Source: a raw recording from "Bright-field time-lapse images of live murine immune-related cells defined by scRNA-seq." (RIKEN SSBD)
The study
The depositors filmed single live mouse cells in bright field, then isolated each with an automated cell picker and profiled it by single-cell RNA sequencing, which gave the cell its type. One set covers three cell lines; the other, which includes this movie, covers primary peripheral blood mononuclear cells (CD4+ T, CD8+ T and B cells).

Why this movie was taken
It is one of many recordings made to pair a live cell's label-free appearance over time with its sequencing-defined type; it was not chosen for any event. It shows one primary CD4+ T cell. No treatment, stimulus or control is recorded; medium, temperature and substrate are unknown. Greyscale transmitted light, Nikon Ti2-E, 20x objective, one focal plane; brightness is optical contrast and depends on focus, not a reporter. 30 frames, 1 min apart, 0 to 29 min. The field is a 32 x 32 µm crop, enlarged 4x to 0.08 µm per pixel, with fixed contrast and no frames dropped or averaged. The crop appears to be re-centred on the cell (inferred), so travel across the dish cannot be read.

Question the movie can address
What do the cell's outline, size and internal contrast look like over 29 min, and do they change?

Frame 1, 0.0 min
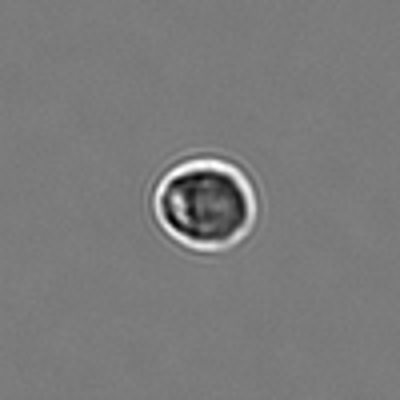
This CD4+ T cell is compact and rounded, with no visible lamellipodium, trailing uropod or bleb, so at this moment it does not look polarised for crawling. It spans roughly 7 to 8 µm, is slightly longer on one axis and flattened along parts of its edge, and fits the small size known for resting mouse lymphocytes, though size alone cannot establish its activation state.

In such cells the nucleus, packed with condensed chromatin, fills most of the volume. A thin cytoplasmic shell holds a few mitochondria and the centrosome with its Golgi, often gathered in a nuclear indentation. Cortical actin and myosin, tied to the membrane by ERM proteins, keep the cell round; chemokine or antigen-receptor signals can loosen that cortex and drive protrusion or spreading within minutes.

Contrast here comes from refraction in unlabelled material. The sharp, unbroken rim suggests an intact boundary. Inside, a bright crescent beside a darker band at one end sets that end apart from the mottled remainder; the larger region is probably the nucleus and the crescent a cytoplasmic pocket, but focus could produce a similar pattern.

The recording asks whether this unstimulated-as-far-as-recorded cell holds its outline, size and internal arrangement over 29 min.

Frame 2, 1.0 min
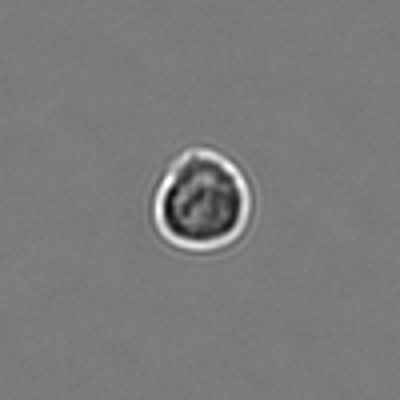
The T cell is not holding a fixed shape. Within a minute it has gone from a blunt oval to a teardrop, drawn out into a small peak with a flattened shoulder beside it, while the opposite side stays smoothly curved. Its dimensions remain about 7.5 by 8 µm, so this looks like rearrangement without obvious swelling or shrinkage.

The cortex has probably weakened or been pushed out locally, by actin polymerisation or by myosin-driven pressure, while staying taut elsewhere. The thinner, fainter rim at the shoulder fits a local difference in edge thickness or height, but a single peak does not establish a lamellipodium, a bleb or a migrating front.

The sharp crescent is gone, replaced by softer pale patches, one beneath the peak, and an oblique dark bar. The long axis has also turned by roughly a right angle, so a loosely attached cell may have rolled, carrying its narrower end around. Rolling or refocusing could explain much of the internal change, making the earlier nucleus and pocket assignment less secure.

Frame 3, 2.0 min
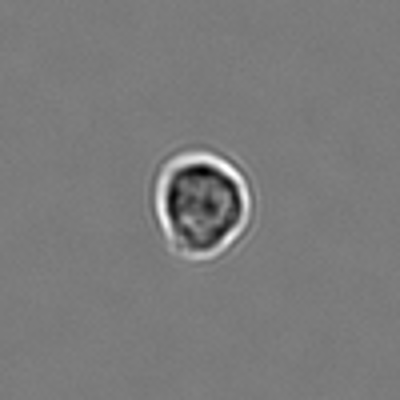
The T cell keeps remodelling its edge, and the deformation does not stay at one visible site. The peak has been replaced by a smooth, rounded contour, while the roughly opposite end is now narrower and carries a small, faint corner that interrupts the strong rim. The cell is about 7.5 by 8.5 µm, marginally longer than before, with no clear sign of swelling.

One possibility is that actomyosin pulled the first peak back while the cortex yielded or actin pushed outward elsewhere, as happens in lymphocytes that make short-lived protrusions without settling on a front. The faint corner would then be a thin membrane fold or a small bleb. Alternatively, the loosely held cell turned over and carried the same weak region around. The pale patches again lie near the narrowed end, which favours rolling somewhat, but the dark bar has become a compact spot, so simple in-plane rotation is not enough. One-minute sampling leaves the two explanations unresolved, and a stable polarity axis is not shown.

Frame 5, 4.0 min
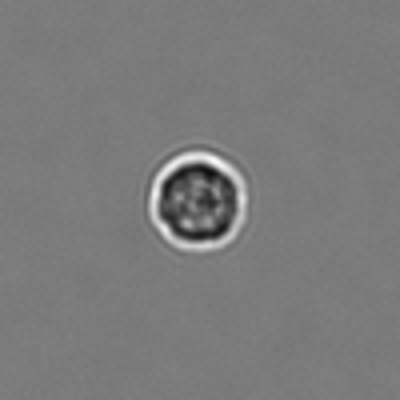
The T cell has drawn its narrowed end back in and is now nearly round, about 8 µm across both ways. The elongation was therefore reversible, with no clear change in size. The faint corner shrank to a small trace at 3 min and is gone at 4 min, leaving a continuous rim with a slight flattening at that site. Meanwhile the opposite side rose into a blunt peak at 3 min, which had largely subsided a minute later.

Between 3 and 4 min the interior as a whole, including the dark central spot and the pale patches near the formerly narrowed end, kept its pattern without turning while the peak went down. This shifts the balance from rolling towards local cortical remodelling for that minute. From 2 to 3 min the dark spot seems to persist, but the rest of the mottling matches too poorly to rule out a tilt or focus change. Probably actomyosin tension retracted each bulge as the cortex re-formed beneath it. In other cells, blebs and small actin protrusions both come and go within a minute or two, so the mechanism remains open. No lasting front or rear has formed.

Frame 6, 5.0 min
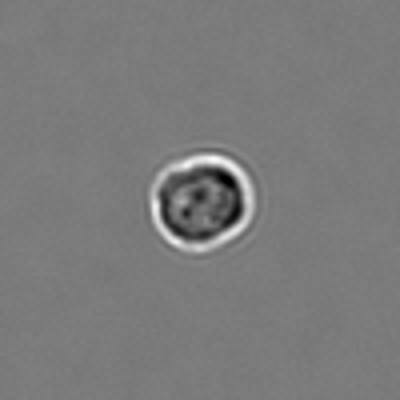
The T cell has left its nearly round state within a minute, so rounding at 4 min was a pause in remodelling rather than a settled resting shape. It now measures about 8.4 by 7.9 µm, and a shallow notch separates a low shoulder with a weaker rim from a broader, smoothly curved lobe. The opposite flank is flattened. The slight widening is too small to read as swelling.

Probably the cortex contracted or stayed anchored at the notch while the neighbouring edge bulged; two adjacent bulges could leave the same dip. No thin sheet or tail extends from either lobe.

Inside, two compact dark spots in a smoother, paler region have replaced the mottling, and a dense band lies beneath the broad lobe. The spots might be chromocentres, the clusters of pericentromeric heterochromatin that are landmarks of mouse nuclei (PMC4484393), or nucleoli, or cytoplasmic organelles; without a label they cannot be told apart. Such wholesale change brings rolling or a focal shift back as a contributor, though neither alone readily explains a new notch.

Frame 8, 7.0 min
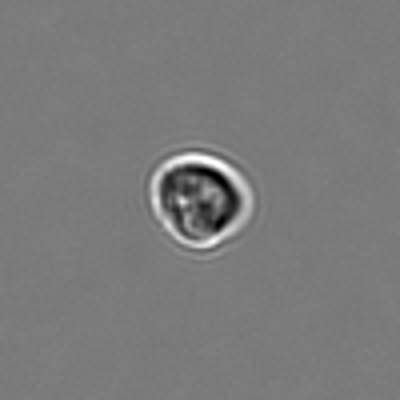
The T cell keeps redistributing its edge without swelling. By 6 min the notch had filled to a flat flank, leaving a smooth oval with a blunt end opposite. At 7 min that end is a narrower lobe, set off by a slight indentation from a flank whose rim has become broad and faint, while the far side bulges smoothly. The cell still measures about 8.2 by 7.6 µm. Probably the cortex tightened at the indentation while the faint flank thinned or lifted from the focal plane. That flank could be an early protrusion, but no extended lamellipodium is visible.

Two dark spots about 2 µm apart can be picked out in each frame, and the line joining them turns the same way by roughly 50° in each minute. The rest of the interior matches such a turn only between 6 and 7 min; between 5 and 6 min it does not turn with the spots, so they may not be the same pair. One turn of the contents is therefore plausible, but a steady rotation is not shown. The blunt end stays in place between 6 and 7 min, so rigid whole-cell rotation is insufficient; internal turning, or rolling combined with reshaping, fits better. Fresh bright granularity could partly reflect focus.

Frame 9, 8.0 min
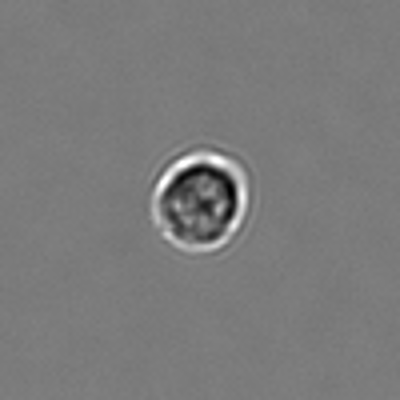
The T cell has pulled in its narrow lobe and the broad, faint flank beside it, so that flank did not grow into a leading edge. The indentation between them has smoothed out, leaving an oval of about 7.7 by 8.0 µm with little size change. Probably actomyosin tightened as the cortex re-formed under the flank, whose rim is now narrower and brighter.

The cell's irregular site is now on the opposite lower flank, where a slight kink has become a small step and the bright rim is interrupted. A membrane fold or starting bleb could do this, as could a tilted edge. The retained dark interior and otherwise sharp outline argue against rupture.

The central dark spot stays put, its fainter partner lies in nearly the same direction, and a pale granule remains nearby but dimmer. Any turn of the contents between 6 and 7 min has therefore not continued, which favours local edge remodelling over rolling for this minute.

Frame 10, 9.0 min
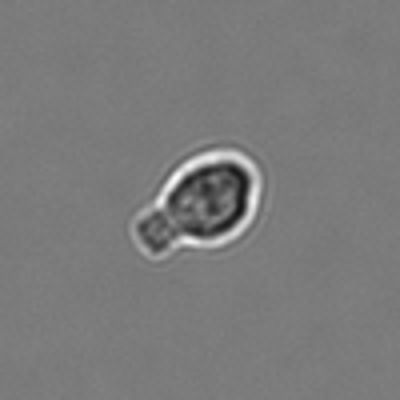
The T cell has pushed out a large lobe, its first clear long-axis asymmetry. The lobe is about 3 µm long and 4 µm wide, and it arose in the same direction as the stepped, broken rim at 8 min, so that step was probably an early protrusion rather than just a tilted edge. The whole cell now spans nearly 12 µm. The main body tapers toward the neck but is still about 7.4 µm at its widest, hardly narrower than the whole cell was at 8 min, and its projected area has not clearly shrunk. If the lobe is rounded in depth it holds about a tenth of the cell's volume, which the body could supply by thinning a few tenths of a micrometre or by losing unseen height, so swelling is not required.

A pressure-driven bleb is one reading: actomyosin squeezes the body, and cytoplasm fills membrane where the cortex has weakened. Blebs of about 3 µm occur in mouse cytotoxic T cells lacking Arp3, though not in their controls (PMC7028084). The lobe's slightly angular outline and mottled contents are less typical of a clear, balloon-like bleb, so a short-lived front or a uropod-like knob remains as possible; re-centring hides travel direction. A faint band crosses the neck, perhaps residual cortex or the nuclear margin. The mottled body probably still holds the nucleus. An adhering platelet or fragment is less likely, given the precursor site and tapered body, but is not excluded.

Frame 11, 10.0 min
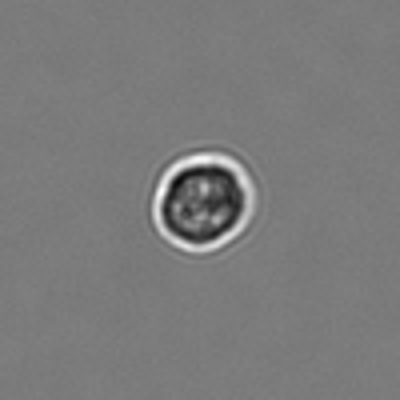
The T cell has lost its large lobe within a minute and is again a compact, slightly oblique oval of about 8.5 by 7.7 µm, so the 9 min asymmetry did not become a stable front or uropod. Its projected area has fallen back from about 61 to 50 µm², and an unbroken rim closes the former neck. This fits the lobe's contents flowing back into the body more than the lobe simply being shed, and no fragment lies in the surrounding field. The body itself has widened only slightly, so the return of contents cannot be read from its width.

The lobe existed for less than two minutes. In Arp3-deficient T cells blebs expand in about 19 s and retract in about 32 s (PMC7028084), and in other cells retraction takes 1 to 2 min as the cortex re-forms (PMC4632591), so this brief life is compatible with a bleb. A short-lived actin-driven protrusion or a transient polarisation could last as briefly. The lobe could also have swung above or beneath the body, out of view. An adhering platelet now looks less likely.

Pale patches and a dark spot stand out more sharply inside, probably because the rounded cell is thicker or has turned; a focus shift could add to this.

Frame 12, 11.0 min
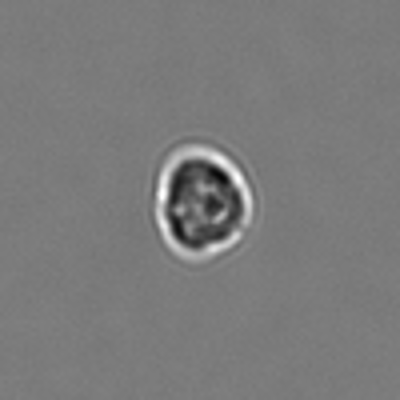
The T cell has broken its compact shape again, lengthening to about 9.5 µm with little change in width (about 7.9 µm), so recovery from the large lobe did not restore a stable sphere. Both ends have bulged and carry a broader, softer rim, while the flanks stay sharper. Probably the cortex yielded at the ends, or they rose out of focus. Projected area is up by roughly a tenth; part of that may be the softened rim, and a flatter cell would look larger too, so this does not show real swelling.

Beside one end, the margin has a shallow indentation and, farther along, a small break in its bright rim. It resembles the step seen at 8 min, before the large lobe, so it could be another locally weak or folded stretch of cortex, but no lobe extends from it now.

The dark spot just off centre and the pale patches around it stay in nearly the same places, though sharpened or dimmed. That favours edge remodelling around a largely retained interior over wholesale rolling during this minute.

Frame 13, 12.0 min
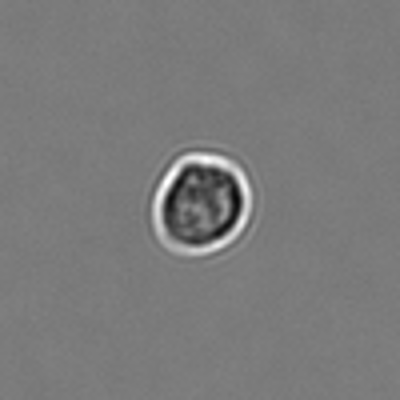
The T cell has shortened again and sealed its irregular margin. It is now an oblique oval of about 8.7 by 7.6 µm, its greatest length down from 9.5 µm and lying along a different axis, with no widening. The projected area is smaller, but a rounder cell may simply be taller, so this need not mean volume loss. Probably cortical tension drew both bulged ends inward.

The indentation and rim break have given way to a smooth, continuous contour without producing a lobe. A break like the one at 8 min therefore does not reliably precede a large protrusion; it may mark a fold or weak stretch of cortex that can be repaired, or an edge tilted out of focus. Rounding remains incomplete: the opposite side has a flattened flank ending in a blunt corner.

The compact dark spot and bright granules have been replaced by softer mottling and a pale arc beside a dark peripheral band. Unlike the previous minute, the interior offers no secure landmark, so rolling or a focal shift may have accompanied the contraction.

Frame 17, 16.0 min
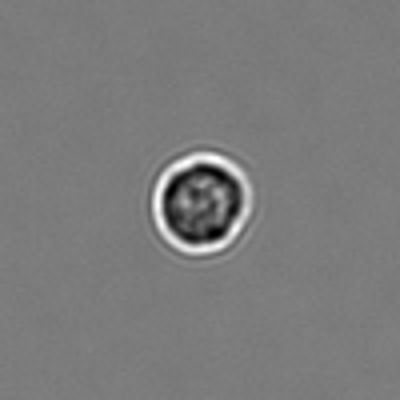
The T cell makes no lobe in these four minutes, but its edge has not gone quiet. Its flat flank and blunt corner gave way to a slightly angular outline at 13 min, then to an oblique oval of roughly 8.8 by 7.4 µm at 14 min, as elongated for its width as the cell was at 11 min. By 16 min it is nearly round again, at about 8 by 8.2 µm, with a small flattening on one flank and no clear size change.

At 15 min a faint, low bump interrupted the rim, dimming it as deeply as the 8 min step did, but a minute later the edge was continuous. Probably the cortex yielded briefly and was re-formed before much cytoplasm could enter, as in a small bleb; a fold or tilted edge remains possible. This further weakens such breaks as predictors of large protrusions.

The dark band inside the margin has become more continuous, probably because the rounded cell is thicker, though focus could contribute. Its densest patch changes position between 14 and 16 min, so internal turning is unresolved. No lasting polarity appears.

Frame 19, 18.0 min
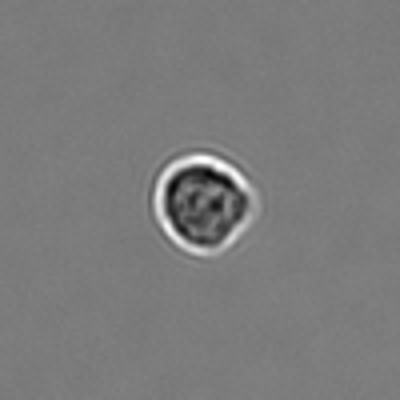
The T cell goes on reshaping, raising two modest bulges in succession about a quarter-turn apart. By 17 min one end rises into a broad, blunt dome with a softened rim, lengthening the cell to about 8.5 by 7.7 µm. At 18 min that end is smooth and sharp-edged again, while a neighbouring flank comes to a faint-rimmed corner between two straightened sides. The cell measures roughly 8.5 by 8.3 µm, with no clear swelling.

Probably the cortex re-formed under the dome as pressure or actin growth pushed out the corner. Rolling could have carried one weak region around, but the change from dome to corner would still require reshaping. No sheet or lasting front is visible.

Inside, a ring-like pattern at 17 min gives way to two dark spots about 1.8 µm apart, close to the spacing at 5 to 7 min. They may be the same nuclear features returning to focus, but the gap in tracking prevents identification.

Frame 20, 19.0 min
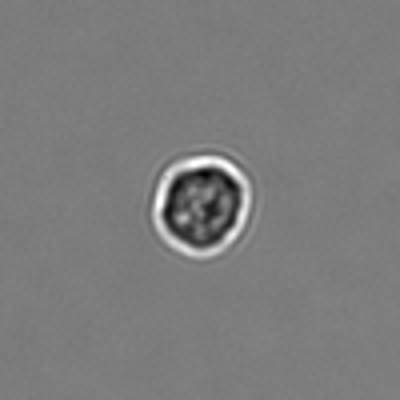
The T cell has drawn its faint-rimmed corner back in within a minute, so that bulge, like the others, did not become a front or grow into a lobe. A continuous, brighter rim now runs across the site, and the cell has narrowed there from about 8.5 to 7.9 µm while its other dimension stays near 8.2 µm. That fits local retraction, probably by actomyosin acting on a re-formed cortex, without evidence of volume loss.

The cell has not relaxed to a smooth circle: its outline is faintly polygonal, with short straight stretches meeting at blunt corners, including a new flattening on the side opposite the lost corner. Cortical tension or membrane attachment may therefore be uneven around the edge, although shallow folds could look similar.

The larger dark spot seems to stay just off centre, but its partner has faded, a bright granule has appeared near the margin, and the interior as a whole is no more alike than in widely separated frames. Slight internal turning, rolling or a focus shift therefore cannot be excluded, and the paired spots remain an unreliable nuclear landmark.

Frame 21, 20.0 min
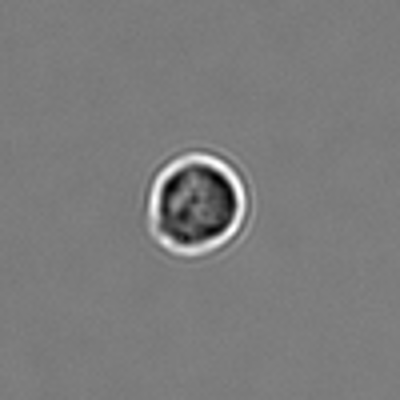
The T cell has smoothed most of its polygonal outline and at the same time developed one small irregular site, so uneven tension around the edge has given way to a single local defect. The rim is now evenly curved along the far flank, but on the flank where the bright granule lay it forms a blunt corner and fades over about 1 µm. The cell measures about 7.6 by 8.2 µm, essentially unchanged.

The dark band inside the margin is also paler at this corner, which fits a little cytoplasm pushing against locally weak cortex, as in a starting bleb. A membrane fold or tilted edge remains possible. It resembles the 8 min step, but similar breaks have since closed without producing a lobe, so its fate cannot be predicted.

The granule is gone and the interior is smoother, with a dark patch now toward the weak site and a smaller spot near the centre. Contents have probably turned or a different plane has come into focus; the spots cannot be matched securely to the earlier pair.

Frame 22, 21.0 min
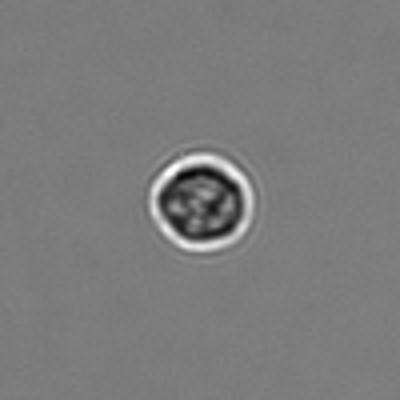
The T cell has closed its irregular site without making a lobe: where the rim faded at 20 min, an unbroken rim now runs along a straightened flank. That fits a starting bleb halted as cortex re-formed beneath it, although a flattened fold or a tilted edge brought level could look the same. Like the breaks at 11 and 15 min, this one was repaired within about a minute, so only the 8 min step was followed by a large protrusion.

The cell now measures about 8.2 by 7.8 µm, with its slight long axis turned by roughly a right angle and no evidence of swelling. Short straight stretches again meet at blunt corners, so uneven cortical tension has probably returned.

Inside, several pale patches surround a dark spot on the side away from the repaired flank, replacing the smoother texture. The patches could be chromatin-poor nuclear regions or cytoplasmic organelles. With no secure landmark, rolling or a focal shift may have contributed to both the new pattern and the closed edge.

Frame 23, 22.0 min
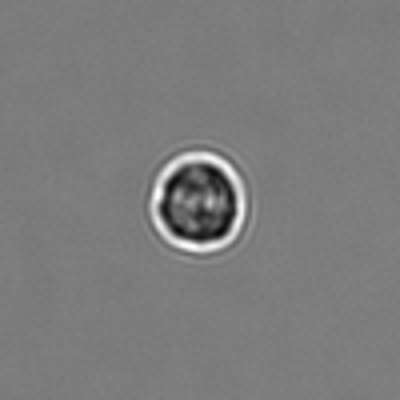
The T cell has smoothed most of its blunt corners and shifted its slight elongation by about a right angle again, to roughly 7.6 by 8.1 µm. The flanks have drawn in while the perpendicular dimension lengthened a little, so cortical tension has probably been redistributed around nearly constant contents. The changes are only a few tenths of a micrometre, too small to read as volume loss or a lasting axis.

One flank now carries a shallow step where the rim brightens and presses slightly inward beside a low shoulder. Unlike the faded rim at 20 min, this edge stays continuous and bright, which fits a small membrane fold or local contraction better than a bleb filling with cytoplasm, though edge tilt could also contribute.

Inside, the scattered pale patches have been replaced by a row of three or four pale streaks across the middle, the brightest just off centre above a dark patch; overall contrast has not softened. None of these can be matched securely to the 21 min pattern, so rolling, internal turning or refocusing remains possible.

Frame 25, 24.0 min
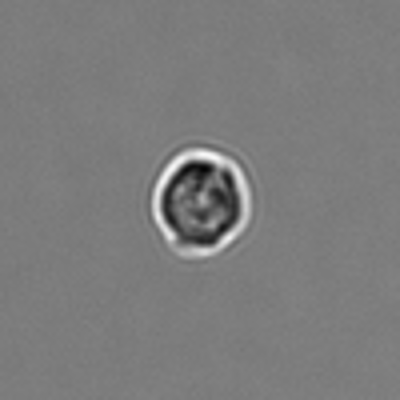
The T cell has opened a new irregular site after smoothing the shallow step of 22 min, so remodelling has moved along its edge rather than stopping. At 23 min one flank straightened and the rim softened at the corner beyond it. By 24 min that corner has become a low, faint-rimmed shelf, stepped outward where the bright edge breaks. The cell now spans about 7.9 by 8.8 µm, with the shelf contributing to the greater length, so real swelling is not needed to explain it.

Probably the cortex weakened or detached there and cytoplasm began to push the membrane out, as in a starting bleb. A small actin-driven protrusion, fold or tilted edge remains possible. The site resembles the 8 min step, but most similar breaks closed without making a lobe.

Roughly opposite, the edge has a slight kink and a pale gap crosses the dark band inside it, perhaps a second fold or a cytoplasmic pocket reaching the margin. The interior mottling has rearranged again, so turning or a focal shift may contribute.

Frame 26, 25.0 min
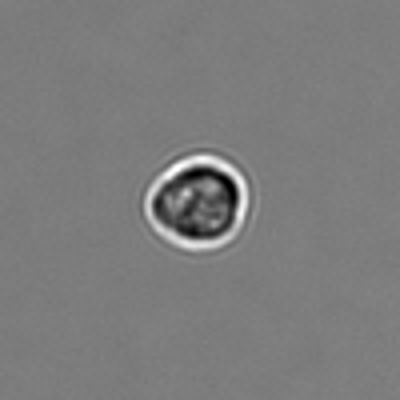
The T cell has absorbed its faint-rimmed shelf within a minute and become egg-shaped, with a continuous rim and a blunt, narrower end about an eighth to a quarter of a turn away from the old site. It spans about 8.2 by 7.8 µm, down from 8.8 µm along its former length, and shows no clear swelling. Like most earlier rim breaks, this one did not lead to a large lobe.

Probably the cortex re-formed under the shelf while cytoplasm was pushed into the neighbouring edge. The new end is edged by straighter flanks, and the dark band thins where it joins the body, which fits a broad, shallow bulge. A small roll could instead have carried the shelf around, but its faint, stepped rim would still have had to smooth out.

The pale gap opposite has closed beneath a thick dark band, so it was no lasting opening. A bright granule beside an oblique dark bar replaces the former pattern, leaving internal turning or refocusing possible.

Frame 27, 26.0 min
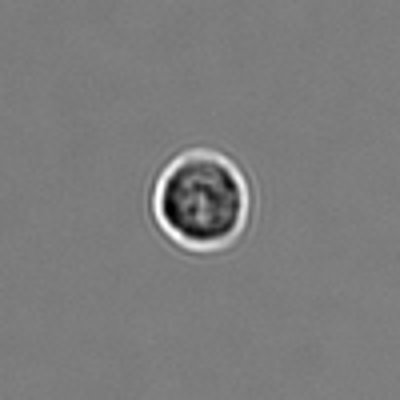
The T cell has drawn its narrow end back within a minute and is a smooth oval again, so the egg shape was another passing deformation and not the start of a lasting front or rear. It has shortened along the former long axis from about 8.3 to 7.6 µm and lengthened across it from about 7.7 to 8.2 µm, which fits nearly constant contents being redistributed without clear swelling.

Probably actomyosin tightened a re-formed cortex at the narrow end, where the rim is now sharp over a dense dark band, and the displaced cytoplasm pushed out a neighbouring side about a quarter-turn away. That side has become a low dome with a broader, dimmer rim and a paler band beneath it, like the dome at 17 min. The edge there may be thinner or lifted out of focus, but its rim is unbroken. Roughly opposite the dome, a second stretch of rim has dimmed about as much without yet bulging, so the cortex may be weak, or the edge tilted, at both places.

Inside, an arched dark bar, a small dark spot and a pale streak replace the bright granule and oblique bar. Rolling could therefore have contributed to the change of axis, although it would not by itself explain the lost taper.

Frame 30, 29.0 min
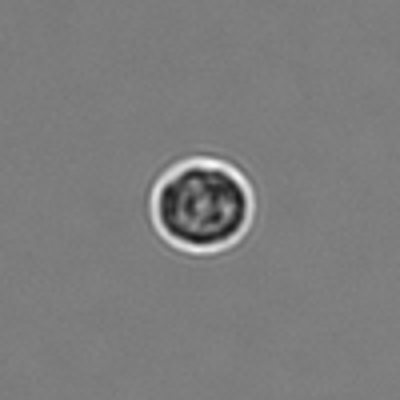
The T cell ends the recording still reshaping and near its starting size. By 27 min the low dome has firmed to a bright rim, while the flank that had dimmed opposite it bulges into a faint-rimmed corner with a stepped edge. At 28 min the cell is narrower, about 7.3 by 8.3 µm, and the faint corner lies about a tenth of a turn farther round. By 29 min it has gone, leaving a continuous rim and a slightly flattened oval of about 8.4 by 7.7 µm.

Probably the cortex yielded and was re-formed, with the weak stretch either spreading sideways or carried by a small turn. A fold remains possible. The shifting interior mottling cannot settle this, and the nucleus was never securely identified.

Over 29 min, the cell repeatedly deformed and recovered, once with a large lobe, without a lasting front or tail, sustained spreading or clear swelling. The clearest rim breaks all fell on the same half of its outline, which could mean a persistently weaker or differently attached side, or only a tilt in cell or lighting. This suggests a living cell with an active cortex, but does not establish its activation state or ability to migrate.

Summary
This CD4+ T cell behaved as a small, compact body under cortical tension whose edge kept yielding and recovering. In lymphocytes generally, membrane-anchored actin and myosin hold the cell round; bulges form where that cortex weakens or actin pushes outward, and retract as it re-forms. That mechanism is inferred here, because nothing was labelled.

The cell began as a compact oval (0 min), formed passing peaks and narrowed ends (1 to 3 min), and was nearly round by 4 min. A notch and lobes followed (5 to 7 min). A stepped, broken rim at 8 min preceded a lobe about 3 µm long in the same direction at 9 min, which was gone by 10 min. The cell lengthened at 11 min, shortened at 12 min, was drawn into an oval at 14 min and rounded by 16 min. From 17 to 28 min it raised domes, corners and a shelf that mostly vanished within a minute or two. It ended as a slightly flattened oval (29 min), with no lasting front, tail or spreading.

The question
The movie answers the question partly. It answers clearly for outline: the edge changed in almost every minute, most strongly at 9 min, when length was about 1.6 times width. In other frames that ratio stayed at or below about 1.2, and the cell was closest to round at 3 to 4 and 27 min. Projected size stayed mostly 7 to 9 µm (about 46 to 58 µm²), with brief extensions to about 9.5 µm (11 min) and nearly 12 µm, or about 61 µm² (9 min), and no sustained swelling. Constant volume is not shown, because height is unseen.

Internal contrast also changed, from a crescent (0 min) to granular mottling (7 min), softer mottling (12 min), pale patches (21 min) and curved dark features (29 min). The pattern was clearly kept from one minute to the next only at 3 to 4 and 10 to 11 min, and less surely at 7 to 8 min. Elsewhere consecutive frames were mostly no more alike than distant ones, so whether the contents moved, the cell rolled or focus shifted remains unresolved.

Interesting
1. The large lobe came and went within two minutes (8 to 10 min). A pressure-driven bleb is a reasonable reading, with low to moderate confidence: in mouse cytotoxic T cells lacking Arp3, blebs about 3 µm across grow and retract in under a minute, but control cells showed none (PMC7028084). A brief polarisation is the main alternative, since some human naive T cells polarise on the spot for a few minutes in serum (PMC10562802); a lobe turned out of view is also possible. Membrane and F-actin reporters imaged every few seconds in 3D would show whether membrane leads cortex, and myosin inhibition should reduce blebs.

2. Faint or broken rims recurred (2, 8, 11, 15, 18, 20, 24 and 27 to 28 min), but only the 8 min break led to a large lobe. Their recurrence is fairly certain, and all lay on one half of the outline. A persistently weak side of the cell is a guess, since folds, tilt or uneven lighting could look similar. Ezrin or moesin imaging, a turned dish and many more cells could test whether they mark the cell and predict lobes.

3. Two dark spots seemed to turn by roughly 50° per minute (5 to 7 min), then stopped, but the rest of the interior fitted such a turn only between 6 and 7 min. One turn of the nucleus or a roll is possible, with low confidence; steady rotation is not supported. A DNA dye plus a centrosome marker, in free and gently immobilised cells, would separate them.

